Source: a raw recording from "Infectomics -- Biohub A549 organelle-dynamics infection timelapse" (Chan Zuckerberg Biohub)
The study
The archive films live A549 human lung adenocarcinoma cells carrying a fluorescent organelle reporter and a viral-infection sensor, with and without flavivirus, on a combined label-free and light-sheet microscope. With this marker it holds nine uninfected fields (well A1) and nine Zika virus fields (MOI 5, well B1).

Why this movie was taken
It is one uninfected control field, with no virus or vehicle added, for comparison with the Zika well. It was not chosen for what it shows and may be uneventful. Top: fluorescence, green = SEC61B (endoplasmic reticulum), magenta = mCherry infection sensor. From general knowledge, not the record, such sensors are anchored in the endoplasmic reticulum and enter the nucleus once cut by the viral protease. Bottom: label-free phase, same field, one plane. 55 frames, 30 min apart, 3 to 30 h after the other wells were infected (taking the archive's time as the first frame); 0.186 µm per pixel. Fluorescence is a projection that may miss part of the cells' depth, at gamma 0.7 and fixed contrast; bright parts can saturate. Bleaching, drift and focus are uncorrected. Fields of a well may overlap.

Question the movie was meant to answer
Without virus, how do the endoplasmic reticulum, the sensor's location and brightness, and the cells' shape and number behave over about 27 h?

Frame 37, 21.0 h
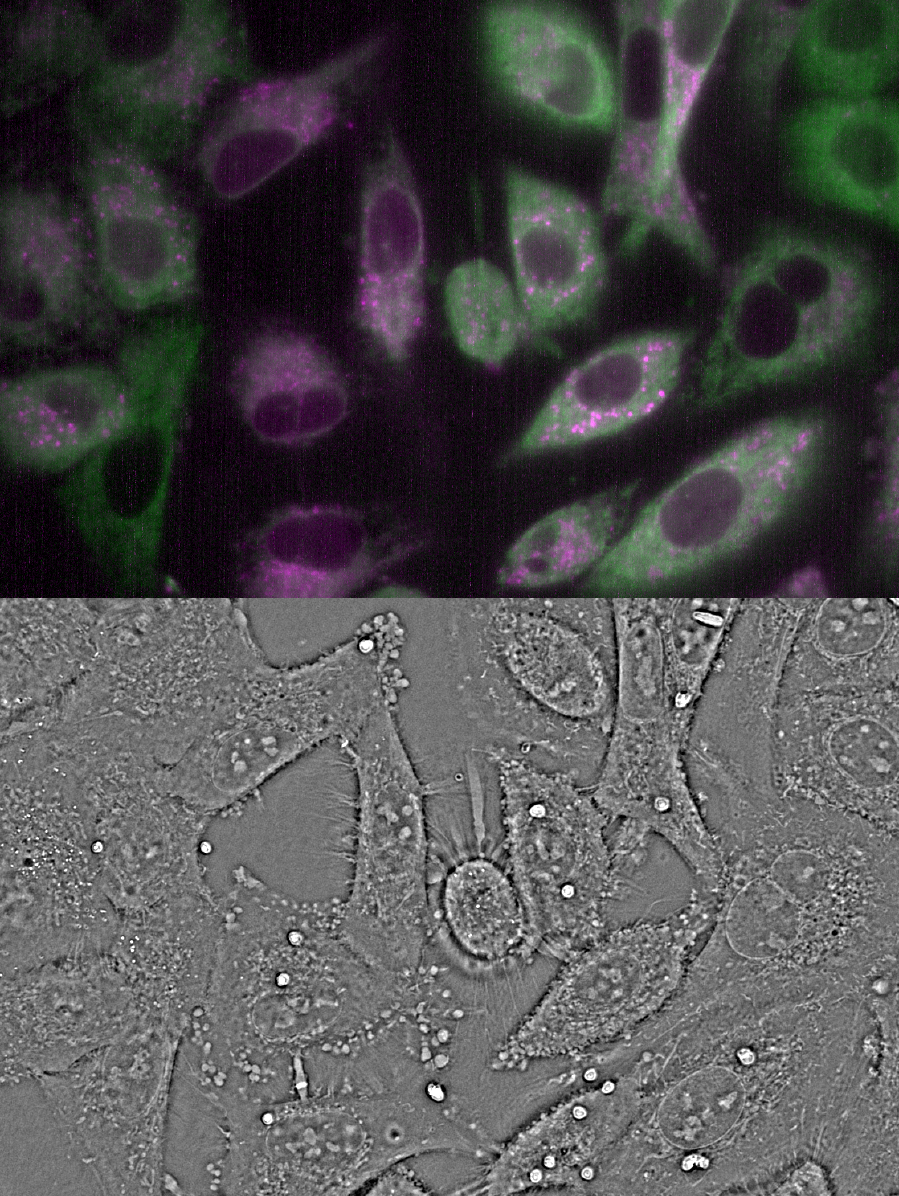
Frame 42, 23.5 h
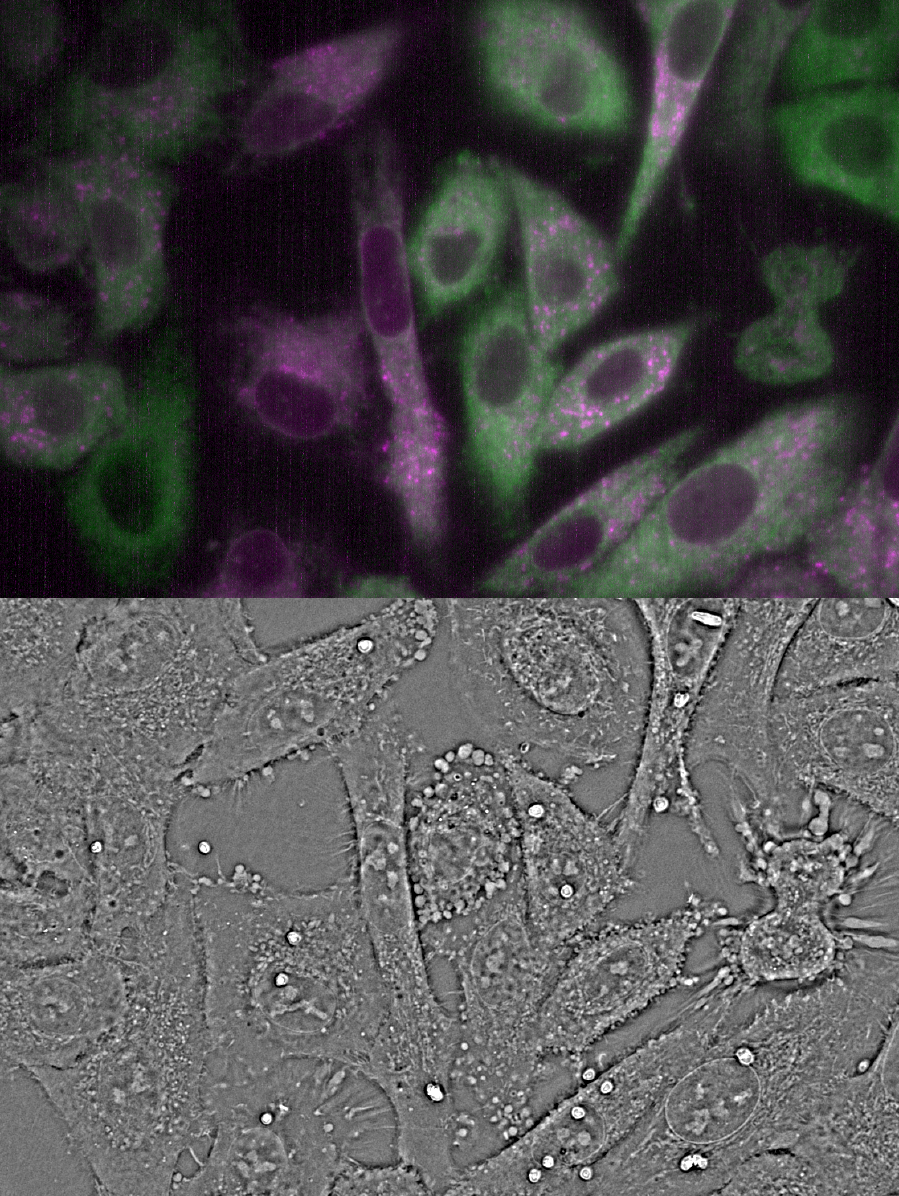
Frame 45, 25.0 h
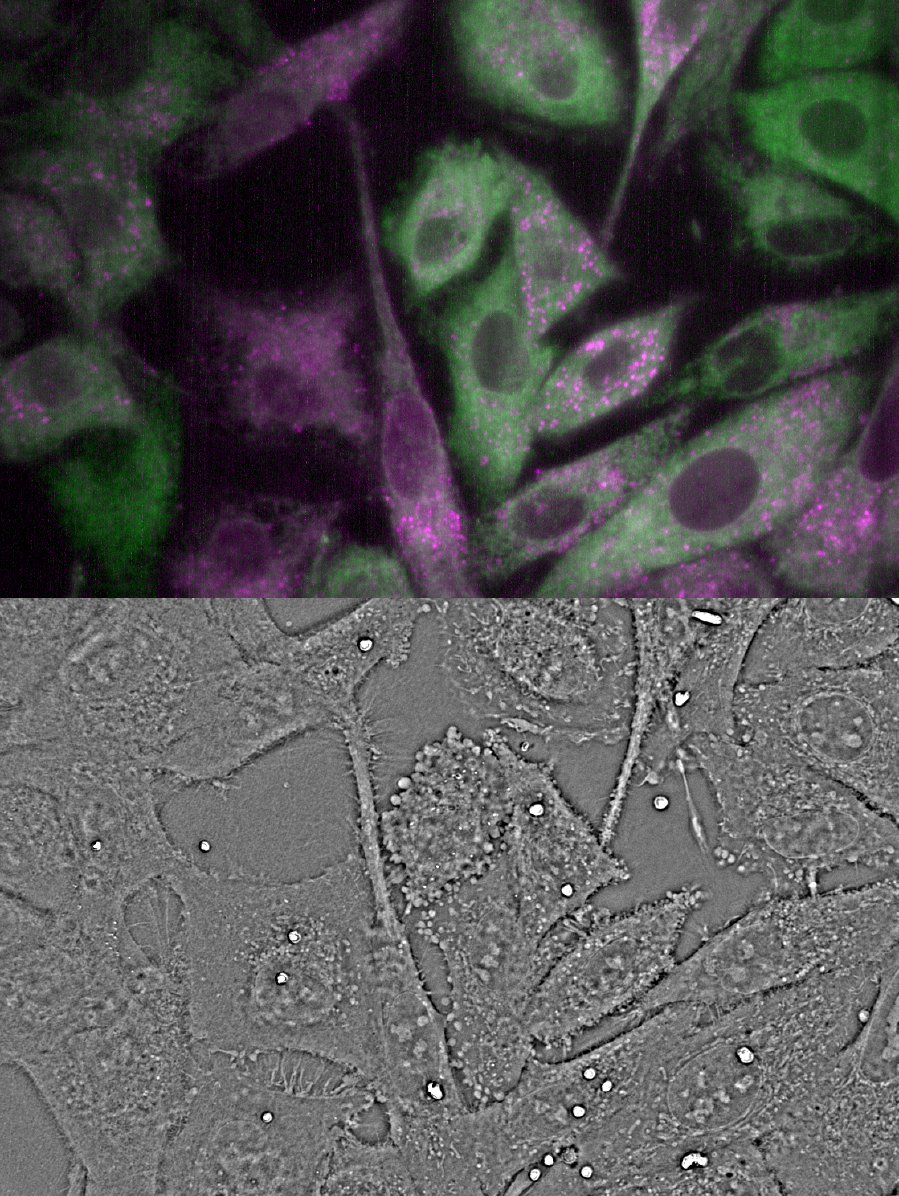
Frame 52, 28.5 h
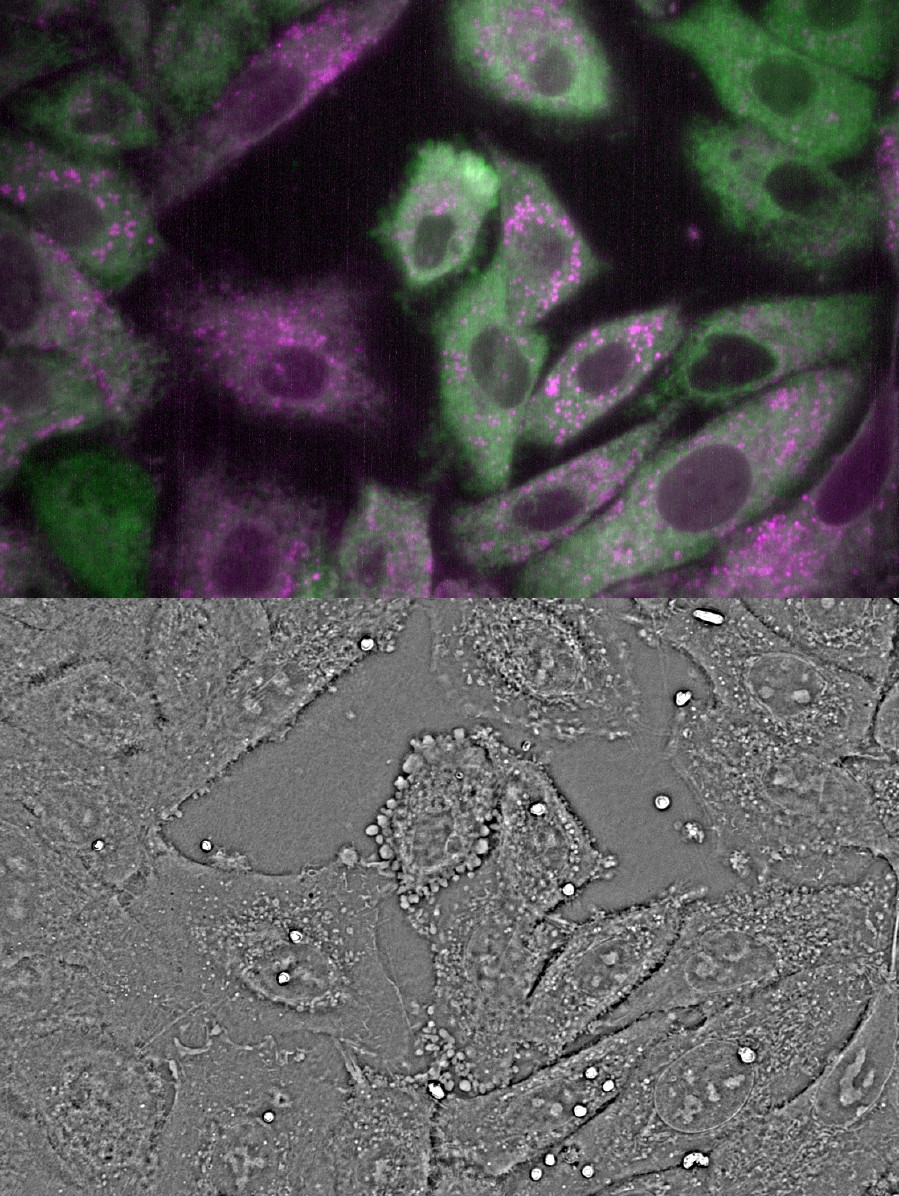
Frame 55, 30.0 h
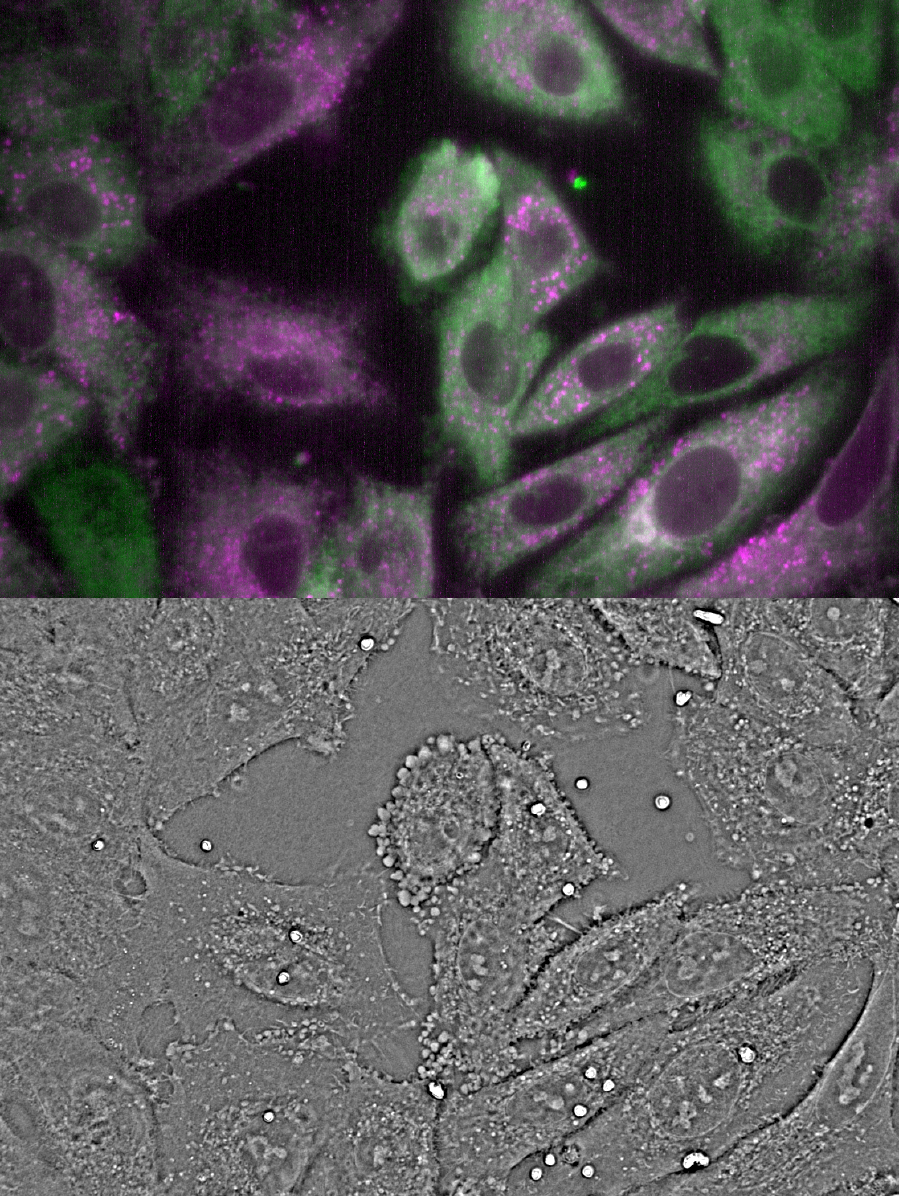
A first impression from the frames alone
One daughter blebs for more than eight hours after division while its sister flattens at once. Seen: from 21.5 h to 30 h phase shows a blebbing margin on the upper daughter, which keeps an intact nucleus, while the lower sister flattens by about 22 h. From about 26 h the SEC61B-rich blebs concentrate at the pole next to the puncta-rich neighbour, so blebbing becomes polarised. Known: blebbing normally ends soon after cytokinesis, as with the other daughters here. Inference: unequal inheritance of adhesions, persistent RhoA/ROCK activity, failed abscission signalling, or a stable bleb-based state held in place by the neighbours. ER filling the blebs suggests they are long-lived rather than fresh, ER-free blebs.

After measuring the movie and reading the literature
One daughter cell keeps bubbling after dividing
In one of about seven divisions followed in uninfected lung cancer cells, one daughter kept a ring of surface bubbles (blebs) for at least 8.5 hours while its sister spread out; one cell in another control field showed a weaker, then similar fringe for about 21 hours before it divided, so this may be ordinary cell-to-cell variation, but the cause was not tested.

Untested first: no label here reports adhesion, contractility, caspases or DNA, and the film stops at 30 h, so the cause and the cell's fate are unknown. The claim concerns one sister pair.

What is seen is real. An A549 cell in an uninfected field rounds at about 20.5-21 h and by 21.5 h has made two daughters. The upper one carries a ring of round blebs in 18 of 18 frames to the end. Its free edge holds 0.81-1.80 discs per 10 µm, more than each of two neighbours in 18 of 18 frames and more than its sister in 17 of 18. The nucleus stays whole and the outline grows from 221 to 330-363 µm², which argues against apoptosis.

Several details fail. The sister keeps 0.7-1.1 discs at first, falls to 0.2-0.3 near 24.5-25.5 h and partly returns. Blebs stay around most of the margin; only fluorescence gathers in a cap, in both ER-anchored channels, and the fluorescence projection can turn a thick or folded contact zone into a bright patch. The projection cannot make the bleb ring, which is in single-plane phase. With 30 min between frames, a bleb present in every frame is not shown to be the same bleb; positions agree no better than chance, in a test without a positive control.

Whether division matters is undecided. About 14 other daughters followed for shorter or equal windows lost their widespread blebs, usually within 0.5-3 h, though one kept a tip cluster for about 4 h. That makes this daughter unusual. Against a special division, the mother had marginal discs at 18.5-19 h, before rounding, and one isolated cell in another field kept a fringe over about 21 h, then rounded and divided. That cell is an imperfect match: for its first 11 h its density (mostly 0.3-0.75) overlaps ordinary neighbours, and its blebs largely lack ER. Discs per field rise late in three of five control fields and fall slightly in two, so ageing or light is not a general explanation.

The best inference is a living, poorly respread cell in a culture where some cells bleb readily. A small ER-rimmed body by its nucleus may be a micronucleus, lobe or vacuole.

The record has no paper. The nearest paper opened, PMC3206950, describes interphase blebbing in weakly attached cancer cells; blebbing by a subset of one culture is in an abstract. Only the unequal duration in one sister pair is left as new, too little to carry a general claim.

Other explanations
1. Slow death, about 12 %. For: persistent blebbing, round shape. Against: intact nucleus, no shrinkage, fluorescence kept; dying cells in the Zika movie look rounded and ragged. Needed test: caspase or membrane-integrity label and later frames; cannot be run.
2. Unequal inheritance at division (adhesions, RhoA/ROCK), about 14 %. For: the sisters differ and other daughters stop. Against: mother already had marginal discs; the sister blebs too at frames 38-42 and again late. Needed test: paxillin or myosin label, ROCK inhibitor; cannot be run.
3. Missegregation with a micronucleus, about 7 %. For: round ER-rimmed body. Against: may be vacuole, nuclear lobe or invagination. Needed test: DNA label; cannot be run.
4. Light damage or ageing of the culture as main driver, about 11 %. For: late rise in 3 of 5 control fields. Against: no rise in 2 of 5, and the sister under the same light spreads. Needed test: a lightly exposed field; not available.
5. Projection, focus or display artefact, about 1 % for the blebs. They are in the single-plane phase image, which is not a projection.

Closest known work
Nearest paper opened: PMC3206950 (passages read). COLO 320DM cells that attach weakly bear many blebs outside mitosis, and the authors couple blebbing to nuclear budding; they also state that blebbing is activated during mitosis. Same: non-dying cancer cells, weak attachment, interphase blebs. Differs: large blebs enclose nuclear material; no sister pairs followed for bleb duration in the passages read. Left as new: one sister pair with unequal bleb duration, n = 1.
Abstracts only, not opened: PMC6414319, dynamic non-apoptotic blebbing of human embryonic stem cells stopped by laminin; differs in being after plating, with no division. PMC10778383, induced blebbing in only a subset of HT1080 cells, associated with vimentin distribution; differs in being induced. PMC4328143, polarised stable-bleb state triggered by contractility; here there are many small blebs and no such migration. PMC4632591, bleb expansion and retraction modelled.
Eight searches gave no report of one sister blebbing for hours while the other spreads; that is a limited search.

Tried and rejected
Watershed outlines of sister and neighbours leaked between touching cells; their areas and counts were dropped for free-edge counts assigned by nearest cell axis. So 'flattening' of the sister is by eye, without a usable area. The persistence test gave nothing above its null and had no positive control. Whole-field disc counts include granules and debris and are a trend only. Border discs on a flat cell in field_A_1_001001 may belong to its neighbours and are no longer counted as a repeat. A first script failed on a missing module. Time to end of blebbing was not measured for every pair, which the first reader's check asks for. ER-filled, polarised stable blebs rejected as read: the bright cap is not where phase shows the bleb ring thickest.

